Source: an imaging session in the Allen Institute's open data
# A steady, broadly tuned glutamate input in mouse visual cortex, and how little its neighbours share

About 134 µm below the surface of a mouse's primary visual cortex, a spot roughly the size of a synapse was being hit by pulses of glutamate. When stripes appeared on a screen, the detectable pulses came more than twice as often as in the pauses between them. The spot answered stripes moving in many directions, and apparently stripes that stood still too. Four micrometres away, another active spot took no part in this.

That spot is the one strong signal in a short, dim recording of six minutes and seven candidate sites. The session cannot describe a population of synapses. It does show one visual input at close range: how irregular it is, how long it keeps going, and how little it says on a single trial.

## The system and the experiment

A cortical neuron collects thousands of excitatory synapses on its dendrites. At each one, a spike in the incoming axon may or may not release glutamate. Near the top of layer 2/3, the depth imaged here, those axons can come from nearby neurons, deeper layers, other cortical areas or the thalamus. Watching glutamate shows what is delivered to a neuron before the neuron adds it up.

The sensor was iGluSnFR4f, a membrane protein that glows brighter green when it binds glutamate. In published work it resolves single synapses in living cortex, and its flash after one spike decays with a time constant of about 26 ms (Nature Methods, 2025, PMC12904790). A red voltage sensor, VADER, was imaged alongside it. No voltage signal could be established, so red serves here as a rough check on changes that affect all fluorescence.

The mouse was a six-month-old wild-type male, awake on a running disc, with no task. A fast two-photon microscope followed about ten small patches of labelled dendrite, some 560 µm² in all. The cell type is not recorded, and the patches need not belong to one neuron. A second plane that included a cell body yielded no traces, so no neuron's output is known.

After 30 s of grey screen came 112 trials, each 2 s long, with 1 s of grey between them. Ninety-eight were large gratings drifting at two cycles per second, seven repeats in each of 14 directions, which left two of 16 evenly spaced directions untested. Seven were stationary gratings and seven were blank. A light sensor on the screen confirmed the stimulus times, and tissue movement matched wheel movement to within a quarter of a second early, midway and late in the session.

Only four of the seven sites had fluctuations that clearly outlasted photon noise. Three of these, called A, B and C here, lay within 6 µm of one another, along what looks like a thin process crossing a thicker dendrite. Whether that process is a fine dendrite or an axon is unknown.

## Gratings make brief glutamate pulses more frequent

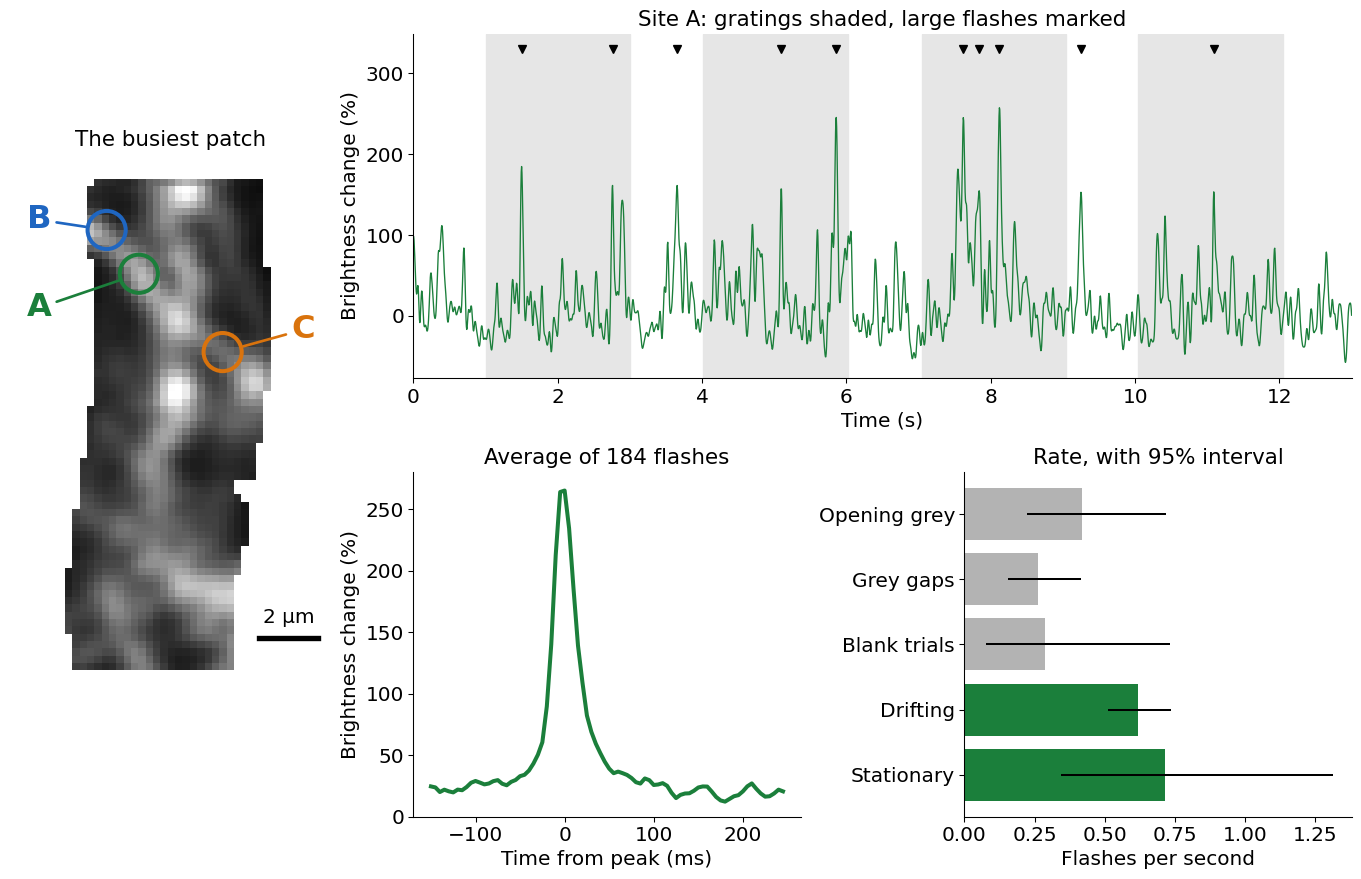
Site A produced 184 large flashes in 381 s; the stretch shown above is busier than most. The next busiest site, C, produced 61, and the others 8 to 24, many of which may be noise. At its peak, the average large flash at A was about 3.6 times the site's usual brightness, an overestimate because noise helps to lift flashes over the threshold. It lasted about 30 ms at half height and decayed with a time constant of 23 ms (95% interval 16 to 37 ms). That matches the sensor's own speed, as expected if glutamate arrives in a still briefer pulse and is quickly cleared.

The large flashes came at 0.26 per second in the grey gaps and 0.62 per second during drifting gratings. A two-second grating drew 1.2 of them on average, and 26 of the 98 gratings drew none. Those gratings did not necessarily meet with silence. Counting smaller flashes, which admits more noise, gave about 0.7 per second in the gaps and 1.6 during gratings, and left only three gratings without one.

Average brightness, which needs no threshold, also rose. Site A was 12% brighter during a grating than just before it (interval 8 to 16%), and it brightened on 80 of 98 trials. With the large flashes left out it was still 8% brighter (interval 6 to 11%). They therefore carry only about three tenths of the response, and the rest probably comes from pulses too small to pick out singly.

The response was 13% on the 60 trials when the wheel was still, and it was unchanged after allowing for tissue movement. Stray light from the screen does not explain it, because site C, in the same patch, did not brighten.

The grey comparisons are less tidy. During the opening half minute of grey, A flashed 0.42 times per second, a rate that cannot be told apart from either the gaps or the gratings. The seven blank trials had few large flashes, 0.29 per second, but their mean brightness was 7% above the usual gap level (interval −2 to 17%) and not reliably below that during gratings. Part of what looks like excitation by a grating could therefore be a lull after the previous one.

The likely mechanism is that the grating raises the firing rate of the axon at A, and some of those spikes release glutamate. A missing flash could mean no spike, a failed release or an event too small to see. The recording cannot separate these.

## One input keeps going while the summed signal fades

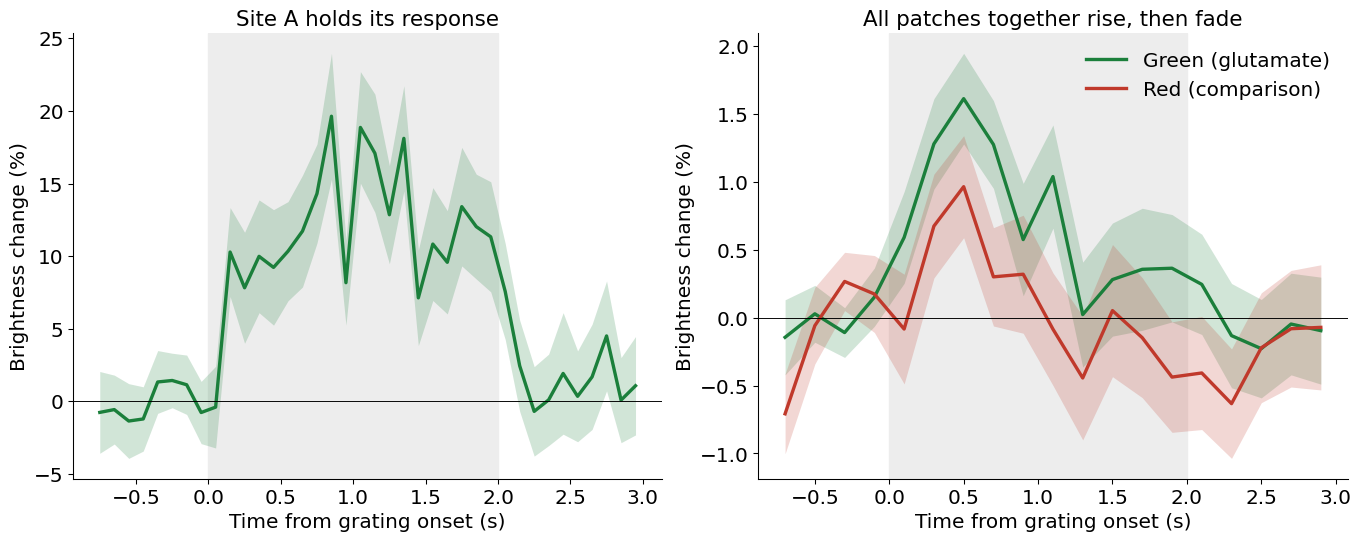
Site A showed no change in the first 100 ms of a grating and was responding within the next 100 ms, although the timing is itself uncertain by a tenth of a second or so. Its response averaged about 9% in the first 0.7 s, was highest near the middle of the trial, and was still about 10% in the last 0.6 s (the coloured bands show standard errors). It returned to baseline about 0.2 s after the grating ended. Nor did the site tire over minutes: it gave 9% in the first half of the session and 15% in the second.

The green light from all the patches together behaved differently. It rose by 1.3% early in the grating (interval 0.8 to 1.8%) and fell back to 0.3% by the end, a reliable decline (p = 0.001). This early rise also tended to shrink over the session, from 1.9% in the first half to 0.7% in the second. Site A supplied only about a twentieth of it, so the rise came mostly from elsewhere in the patches.

One reading is that most inputs to these dendrites adapt within a second, through falling firing rates or depleted vesicles, and that A is an exception. But the summed signal is small enough for optical effects to matter. Red light followed a weaker, similar course, with an early rise of 0.5% that was not significant, and the estimated depth of the tissue shifted by about 0.1 µm. Gratings are also known to dim even plain green fluorescent protein in this area, apparently because widening blood vessels absorb light (eLife, 2025, PMC12119086).

The early rise is probably glutamate, since on still trials it was 1.4% in green and 0.1% in red, though the blank trials were too few to exclude a rebound from the previous grating. The fade could be adaptation, blood or both. Site A's steady response is about ten times larger than either effect.

## The strongest input is not choosy

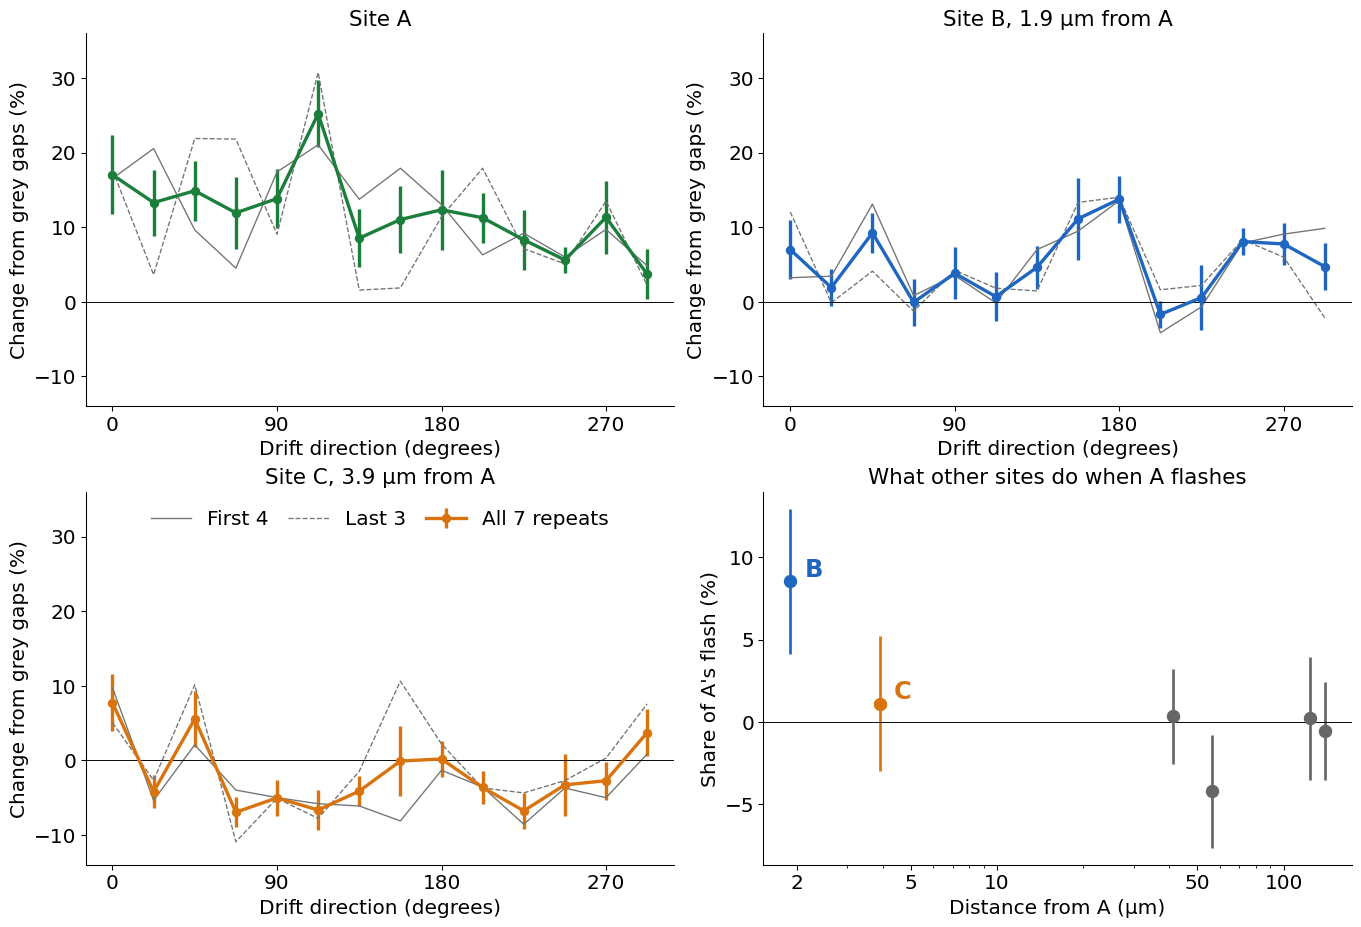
Published recordings with this sensor show spines in visual cortex that prefer particular orientations and flash with each passing cycle of a grating (PMC12904790). Site A did neither clearly. Its mean response was positive for all 14 directions, ranging from 4% to 25%, and the differences among directions were no larger than shuffled trials often produce (p = 0.13). It showed no detectable locking to the two-per-second rhythm of the stripes (p = 0.19).

Motion did not seem to be required. The seven stationary gratings raised its brightness by 14% over the gaps (interval 6 to 22%), against 17% for drifting gratings of the same orientation. They too could not be told apart from the few blank trials.

A mild preference remains possible. A smooth curve through the responses hints at a broad bias towards one side (p = 0.01 to 0.1, depending on how slow drift in brightness is allowed for). Yet the tuning curves from the first four repeats and the last three were unrelated, with a correlation of 0.03. Seven repeats can reveal only strong tuning.

An input like this mainly reports that there is a pattern on the screen. It could come from a broadly tuned neuron that is indifferent to the exact position of the stripes. It could also be two or three differently tuned synapses too close together to resolve. Selection matters as well: in a dim recording, a site that responds to everything is easier to find than one that responds to a single direction.

## Sites a few micrometres apart share few flashes

When A flashed, site B, 1.9 µm away, brightened by only 9% as much in relative terms (interval 4 to 13%), or perhaps 14% once the overestimate of A's flashes is allowed for. Site C, 3.9 µm away, brightened by 1% as much (−3 to 5%), which is indistinguishable from nothing. None of the four sites 41 to 139 µm away brightened with A. Moment-to-moment correlations among all seven sites were at most 0.08, although photon noise pushes such figures down.

The small share at B could be optical blur, glutamate spreading from A, or two axons that sometimes fire together. Whichever it is, most of the signal is gone within 2 µm. Rapid dilution and uptake of glutamate, together with separate incoming axons, would produce this. It fits earlier reports that neighbouring synapses in mouse visual cortex have largely unrelated preferences (PMC12904790).

The neighbours also treated gratings differently. B brightened by 5% (interval 2 to 8%), or 3 to 4% after discounting its share of A. It was the only other site whose response survived a correction for testing seven, though on still trials alone it gave an uncertain 3%. One distant site gave a marginal 3%.

No site was reliably suppressed. C came closest, averaging −2% (interval −5 to 1%) and ranging from −7% to +8% across directions. A spontaneously active axon that is quietened by most gratings would look like this, but that is a guess.

Both neighbours gave hints of direction preference (p = 0.04 for B and 0.008 for C). Their early and late tuning curves correlated at 0.45 and 0.43. The curves of B and C also resembled each other (correlation 0.58), while neither resembled A's. Neither preference survives correction for seven sites, and the preferences and the resemblance all fade when each trial is compared with its own, noisier, preceding gap.

## A handful of inputs says little on one trial

Given 0.7 s of signal from a held-out trial, site A alone distinguished grating from grey 63 to 69% of the time, depending on which part of the grating was used. Chance is 50%, and shuffled labels rarely exceeded 57%. All seven sites together reached 63 to 71%, and the six without A reached 58 to 61%. One site therefore carried most of what could be read.

Direction could not be read reliably. At best the seven sites together identified it on 14 of 98 trials, where chance gives 7 (p about 0.02). Other reasonable choices of baseline gave 9 to 13 trials, mostly no better than chance.

The message at A does not rest on its rare large flashes: with them left out, the site distinguished grating from grey just as well. The limit is its variability. Its brightness over 0.7 s scattered by about 15% from trial to trial, in grey and in gratings alike, which is more than the response itself. Photon noise alone would give about 6%. Irregular firing and chancy release probably supply much of the rest, and a neuron could average them away by pooling inputs, though this recording cannot say how many it needs.

## A fidget changes the tissue for about two seconds

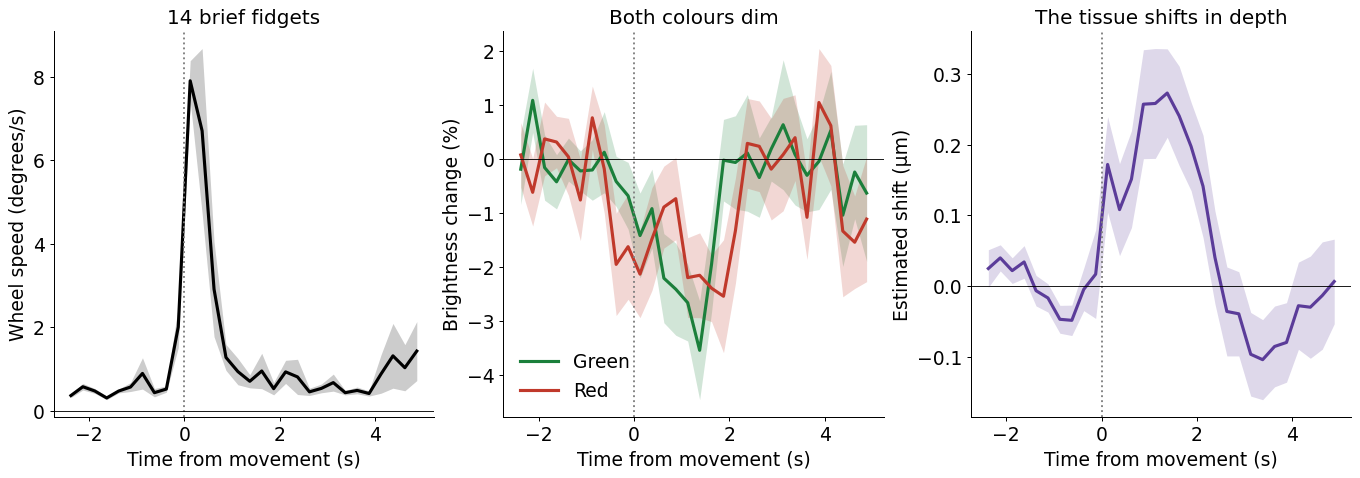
This mouse hardly ran. It advanced the disc by less than one turn in six minutes, in scattered shuffles and twitches. Even so, movement changed the summed fluorescence more than gratings did. About a second after 22 movement onsets, green light had fallen by 3.3% and red by 3.5%, each on 20 of the 22 occasions.

Fourteen of these movements were brief fidgets, typically lasting 0.3 s. They still dimmed green by 2.6% and red by 1.9%. Red dimmed from about the start of the movement, while the green trough came at about 1.3 s, after the wheel had stopped. The estimated depth of the tissue shifted by 0.2 to 0.3 µm over the same period, and brightness and depth had recovered within three seconds.

Because both colours dimmed, this is unlikely to be a drop in glutamate release. A mechanical shift of the brain could do it, and would suit the prompt dimming in red. Blood could contribute to the later trough: running dilates arteries in the somatosensory cortex of mice (eLife, 2020, PMC7556878), and swelling vessels could both absorb light and displace tissue. Vessels were not measured here, however, and the study of plain fluorescent protein in visual cortex found brightening, not dimming, at the start of running (PMC12119086).

Movement did not strengthen A's visual response, which was 9% on 22 trials with movement and 13% on still trials, a difference within the noise. There was too little running to test the effect of real locomotion.

## What this session adds

In this one mouse, a synapse-sized site received irregular glutamate pulses, each lighting the sensor for about 30 ms. It stayed more active than in the grey gaps for as long as a grating was present, and shared almost none of its flashes with a site 4 µm away. Those are the firm results. The large flashes were only the most visible part of its traffic, carrying about three tenths of the response. Adaptation of the surrounding inputs and direction preferences in the neighbours are plausible but unproven, and the dimming after fidgets could be mechanical or vascular. Whether steady, broadly tuned inputs like this one are common at this depth is a question for sessions with many more sites.

